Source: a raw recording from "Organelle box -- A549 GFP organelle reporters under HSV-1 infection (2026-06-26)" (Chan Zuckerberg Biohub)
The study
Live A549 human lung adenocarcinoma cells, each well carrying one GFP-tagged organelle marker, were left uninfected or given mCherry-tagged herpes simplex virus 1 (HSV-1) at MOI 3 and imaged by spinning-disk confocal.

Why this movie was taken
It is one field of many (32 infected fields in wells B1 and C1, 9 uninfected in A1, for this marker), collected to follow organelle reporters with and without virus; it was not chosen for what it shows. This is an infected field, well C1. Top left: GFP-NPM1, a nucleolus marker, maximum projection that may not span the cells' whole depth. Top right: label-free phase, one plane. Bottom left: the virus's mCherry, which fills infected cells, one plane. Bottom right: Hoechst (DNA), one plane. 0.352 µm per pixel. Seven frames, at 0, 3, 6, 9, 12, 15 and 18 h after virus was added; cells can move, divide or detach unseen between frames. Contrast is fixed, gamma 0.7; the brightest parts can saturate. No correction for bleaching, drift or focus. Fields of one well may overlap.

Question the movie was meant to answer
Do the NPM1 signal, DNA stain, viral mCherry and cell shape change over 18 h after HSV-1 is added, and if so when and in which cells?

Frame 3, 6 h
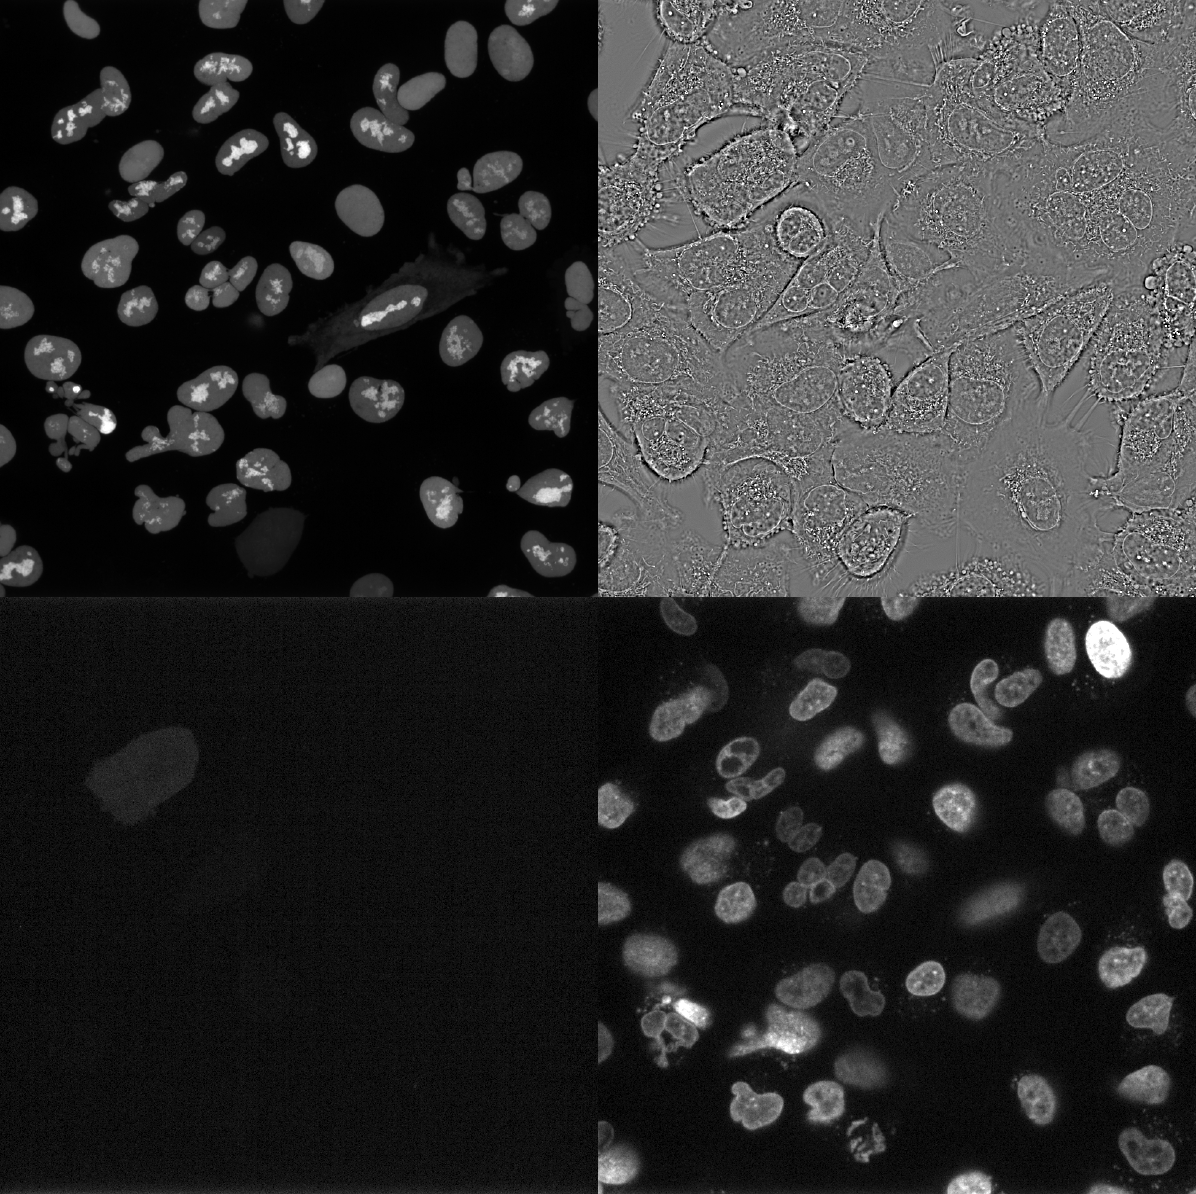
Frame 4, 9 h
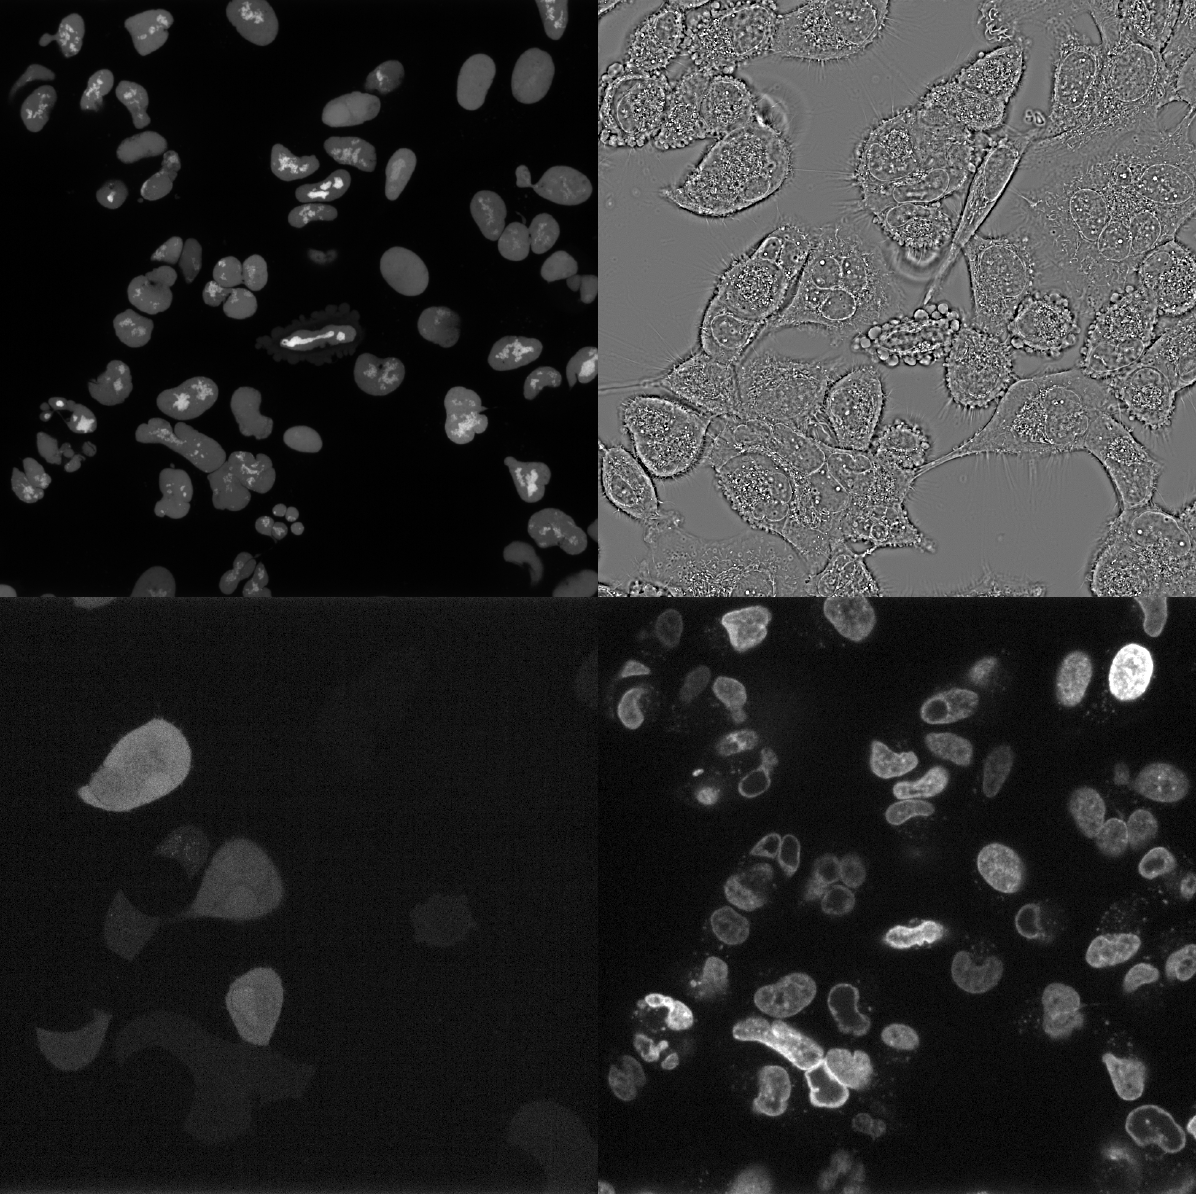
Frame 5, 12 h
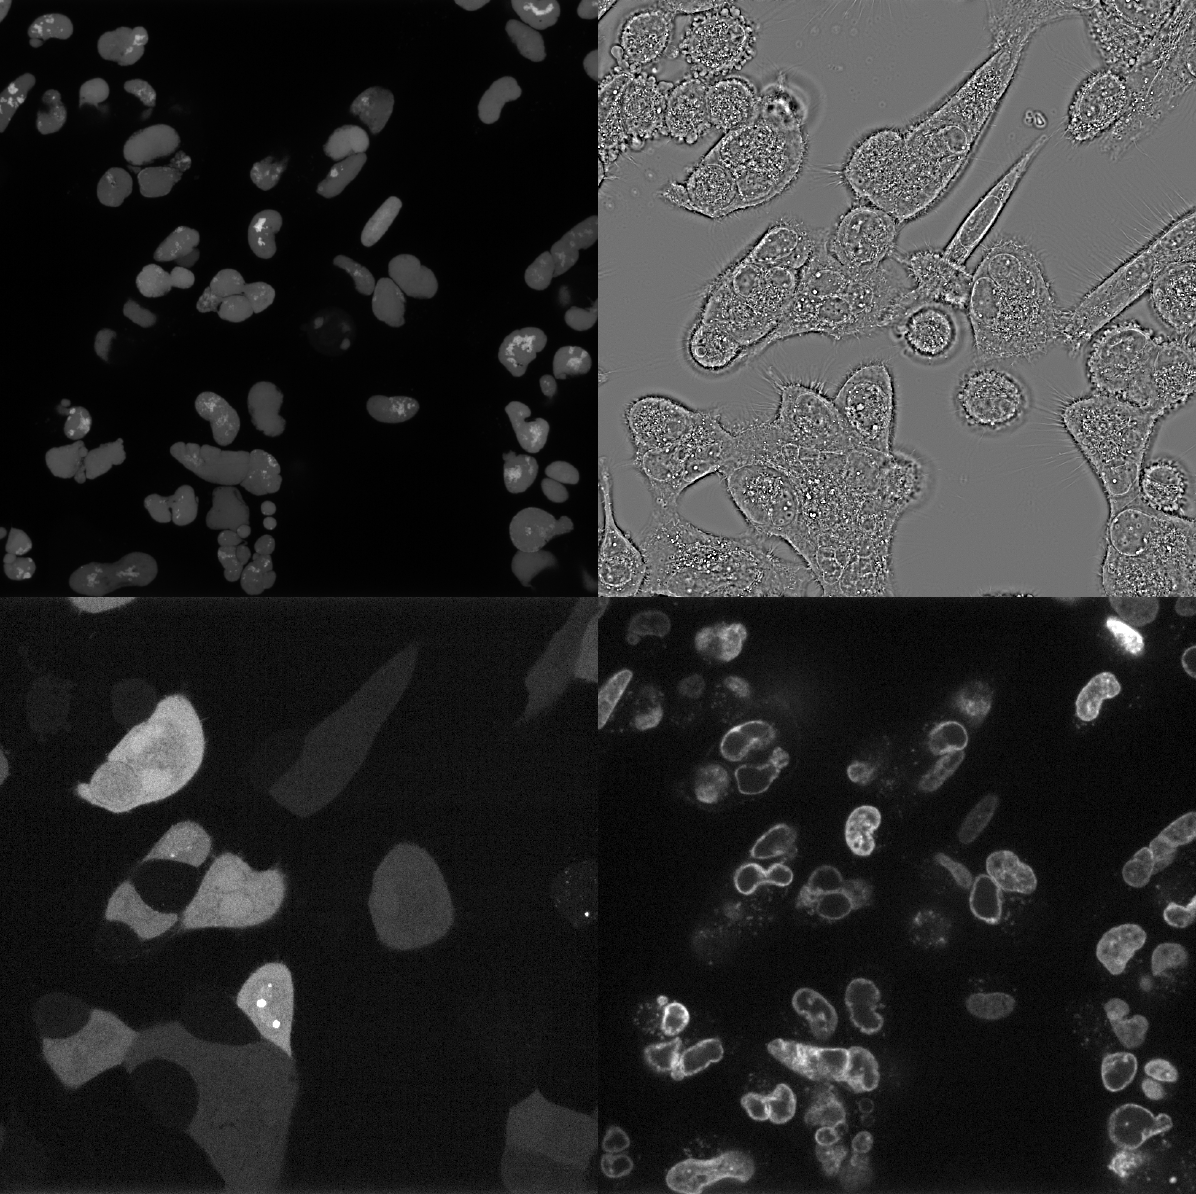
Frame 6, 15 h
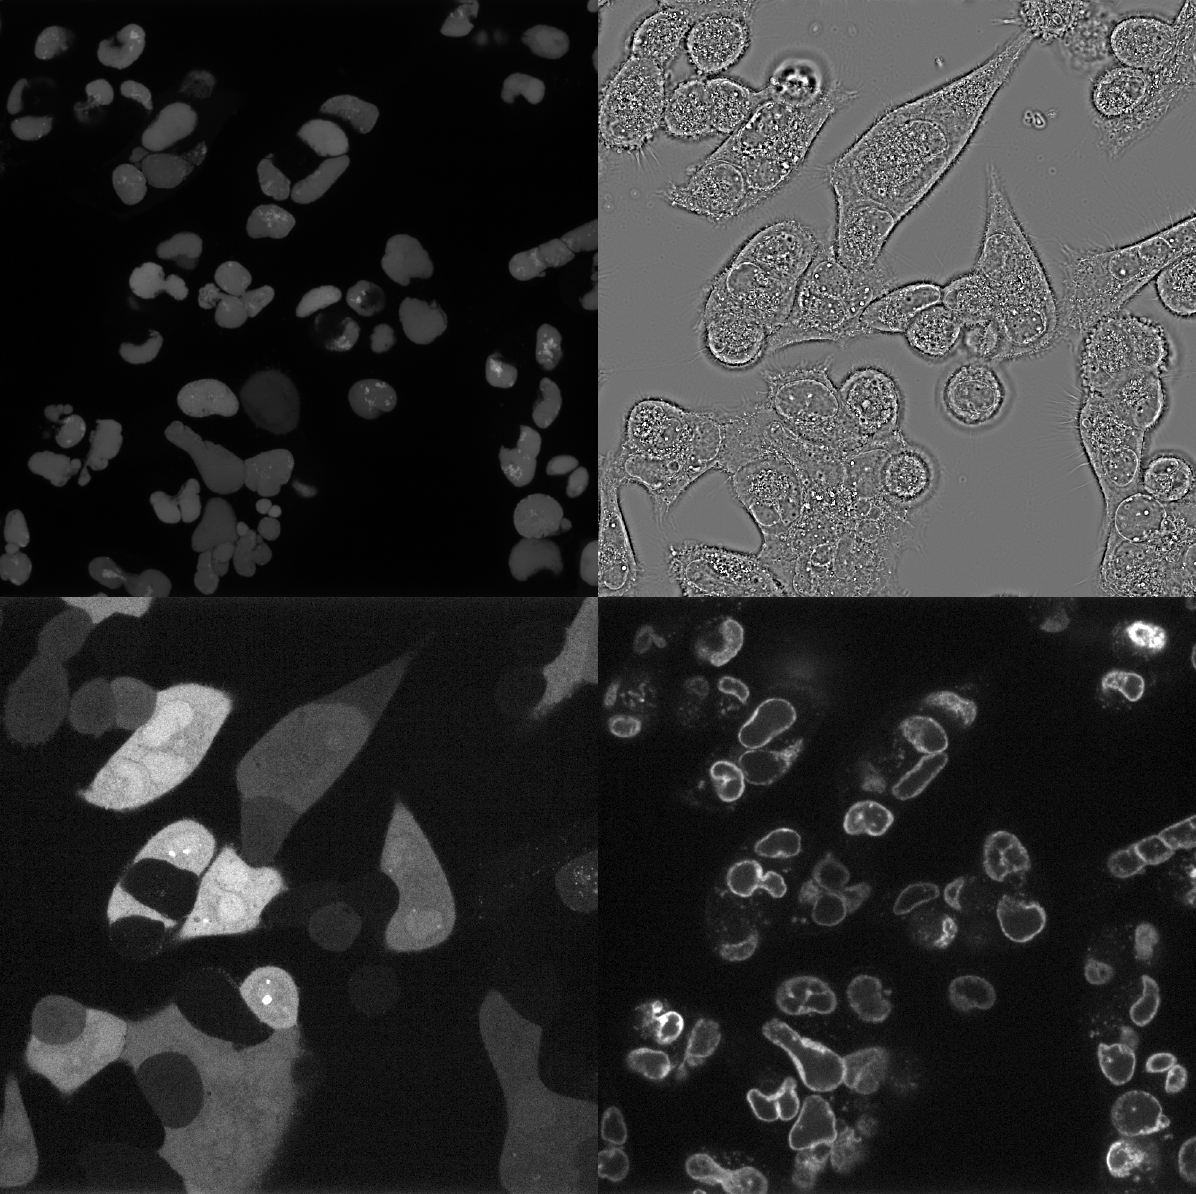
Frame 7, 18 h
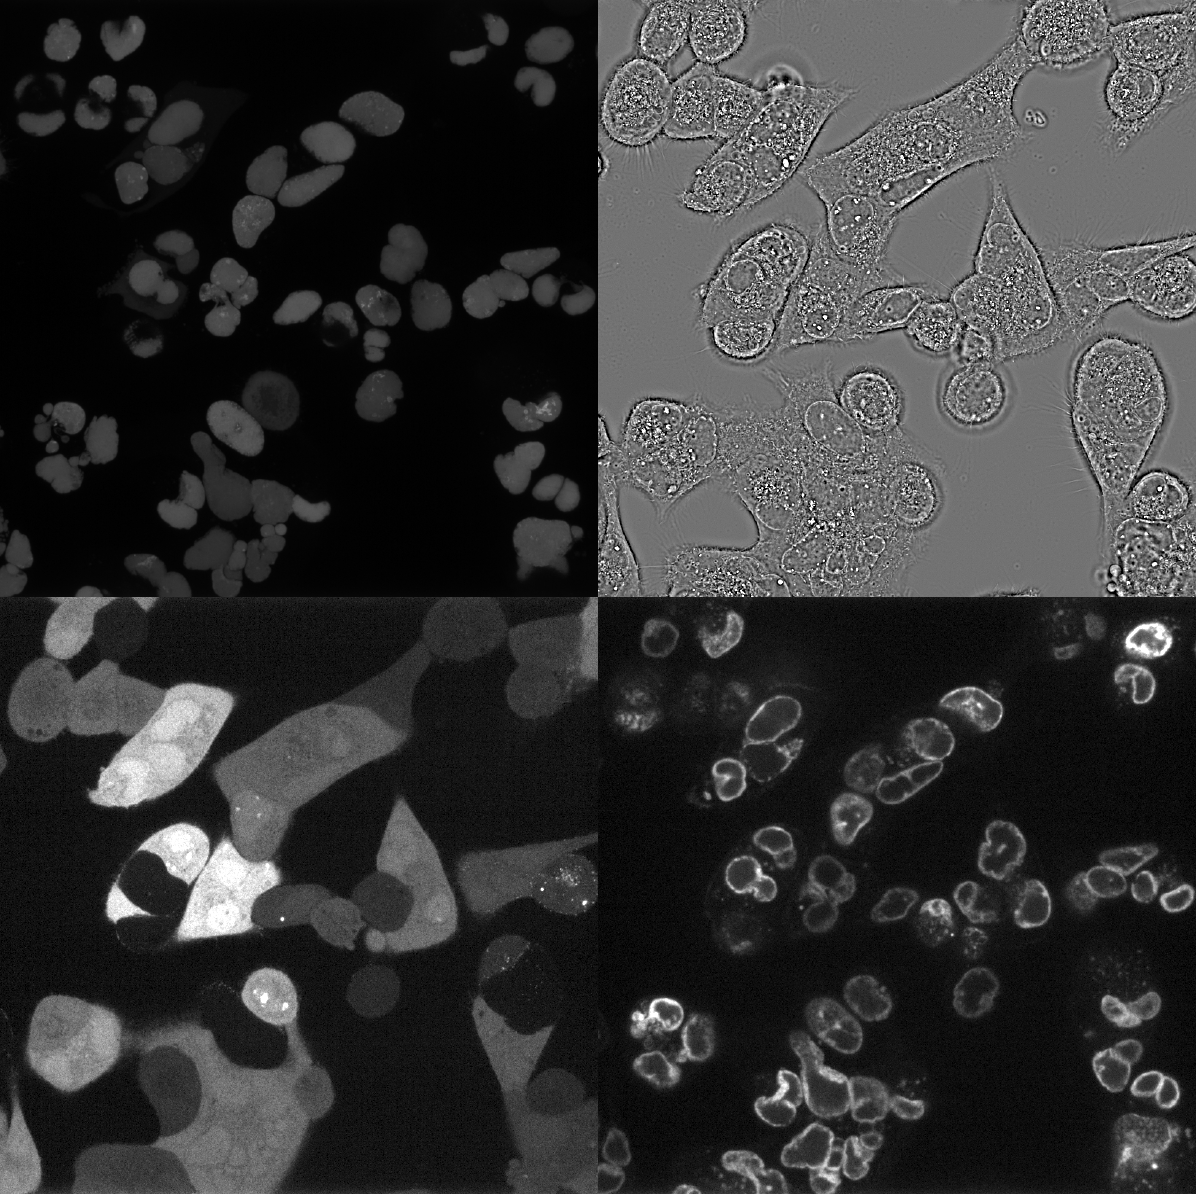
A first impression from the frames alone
NPM1 distribution inverts: the nucleus becomes dimmer than the cytoplasm while a DNA outline persists. Seen: NPM1 is nuclear at 12 h, faintly fills the rounded cell at 15 h, and at 18 h is weaker over the nucleus than in much of the cytoplasm. The DNA still forms a nuclear outline rather than chromosomes. Inference: passive leakage alone should tend toward equal concentrations, so inversion suggests active export, cytoplasmic binding, or exclusion of NPM1 from a crowded nuclear interior. A projection through a rounded cell can add cytoplasmic signal, but would not by itself make the nucleus a local minimum.

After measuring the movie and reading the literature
Infected nuclei spill NPM1, a few over-emptying
Late in herpes infection some lung cells lose the nuclear protein NPM1 into the whole cell within one 3-hour interval while a ring of DNA still marks the nucleus, and in 3 of 9 measured cells (2 of them strongly) the nucleus then looks dimmer than the cytoplasm for at least one frame.

The missing tests come first: no z-stack, inert nuclear reporter, envelope marker or export inhibitor is available, so the mechanism is untested.

What is seen: NPM1 is normally nuclear. In the cell reported, N/C is ~34 at 12 h, 1.20 at 15 h and 0.68 at 18 h. At 18 h the cytoplasm beats the core in 12 of 12 sectors (10 of 10 in a stricter repeat), inside a Hoechst rim that keeps its shape. The observation holds.

It is not unique. In all three other infected movies, from both wells, cells with a DNA rim fill with GFP. Of nine I measured, three fall below 0.9: target, K (0.71-0.73) and, less clearly, A (0.89-0.90, only 4 of 10 sectors below 0.9). Six do not clearly invert (0.96-1.41), one of them poorly fitted. The nine were picked by eye for spill, so this is not a population rate. In two uninfected movies the six filled cells or pairs checked were mitotic or had brighter nuclei.

Could projection have made it? Spill into the whole cell, no. The ratio, possibly in part: GFP is a maximum projection of unknown depth, and cell thickness affects the cytoplasm reading. In flat K and A the dark zone follows the DNA outline and round L and M do not invert, which argues against shape alone. mCherry is one plane and cannot settle it.

Interpretation: the jump from N/C above 20 to near 1 in one 3 h interval (5 of 9 cells, plus K) fits loss of the nuclear barrier better than sustained export (inference). The reader is right that free mixing predicts no overshoot. mCherry stays nuclear-biased (1.15-1.31) in the inverted cells, so small proteins are not obviously crowded out; cytoplasmic retention or exclusion of a large NPM1 oligomer both remain. Against a simple story, the target empties further after leaking, A recovers (0.89 to 1.16), and K recovers by the median (1.07) but not against brighter cytoplasm (0.84).

No paper comes with the record. Nearest opened work is HSV-1 pore dilation and envelope breach by electron microscopy and UL24-linked B23 redistribution. What is left as new is the live timing and the below-1 ratio in 3 of 9 cells. The search covered open papers only. Deciding test: single-plane stacks every few minutes with small and large inert nuclear reporters, and leptomycin B.

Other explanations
1. Cytoplasmic retention (RNA/ribosome or viral-protein binding) after spill, ~40% as a contributor. For: N/C <0.9 in 3 of 9, flat and round cells. Against: 6 of 9 do not invert; A recovers above 1, K partly. No binding data.
2. Exclusion from a crowded nucleus, ~30% as a contributor. For: chromatin-poor interior. Against: mCherry N/C 1.15-1.31 in the three inverted cells (single plane; fusion state unknown). A large NPM1-GFP oligomer could still be excluded.
3. Active export, ~15%. For: NPM1 shuttles; the target moves through equality. Against: jump from N/C >20 to near 1 in one interval, no sustained inversion in most cells. Leptomycin B not available.
4. Projection, thickness or focus effect making the inversion, ~10% for flat K and A, ~15% for the rounded target. For: unknown z range; ratios depend on where cytoplasm is read. Against: in K and A the dark zone follows the DNA outline; round L and M do not invert. Stacks needed.
5. Mitosis, ~3%: mitotic fills show condensed chromatin, the target a smooth rim.
6. Death with plasma-membrane leakage, ~3% at these times: mCherry and GFP are retained.

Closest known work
NEAREST OPENED: PMC6584977 (passages): electron microscopy of HSV-1-infected Vero cells with dilated pores and breached envelope, nuclear material protruding into cytoplasm. Same virus and plausible mechanism; differs in having no NPM1 and no live imaging in the passages read.
PMC3019417 (opened, short abstract): HSV-1 UL24 is involved in and sufficient for B23/NPM1 redistribution; nucleolin dispersal is throughout the nucleus. Same protein and virus; no whole-cell spill or inversion in that text.
PMC9412354 (passages): KSHV, NPM1 diffuse nuclear or marginal; cites HSV-1 dispersal and, in its references, adenovirus protein V moving B23 to cytoplasm (not opened).
PMC7575006 (abstract only): circovirus, NPM1 to nucleoplasm and cytoplasm.
PMC4704560 (passages): US11 binds NPM1 and is partly cytoplasmic; possible anchor, not tested for this.
PMC10535440 (passages): B23 redistribution cited only. PMC5676043 (passages): tagged host proteins in HSV-1, no NPM1 passage returned. PMC9617480 (abstract only): laser rupture of uninfected nuclei.
LEFT AS NEW: the live timing of the NPM1 spill with the DNA shell kept, and the below-1 ratio in 3 of 9 cells.

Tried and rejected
Automatic masks on the target took in the bright neighbour and gave a false N/C of 1.43 at 18 h; replaced by polar profiles. Ring-based screen missed the target and is unreliable in clusters; it flagged one control cell at 0.94, which Hoechst shows is mitotic. Cell C (0.79) rejected: centre off the nucleus. J has a poor rim fit and counts as uninformative; without it the count is 3 of 8. 'Cytoplasm' of A at 12 h, K at 9 h and J at 12 h contains nuclear edge or misses the cell and was not used. Integrated GFP (target 186k, 129k, 141k at 12, 15, 18 h) is not a mass balance because it sums a maximum projection; it falls on spilling in target, A and K. Against the brighter cytoplasm quartile B (0.89), M (0.88) and J (0.91) also dip below 1; not counted, since that choice biases low. Cells were chosen by eye for visible spill, so 3 of 9 is not a population rate.

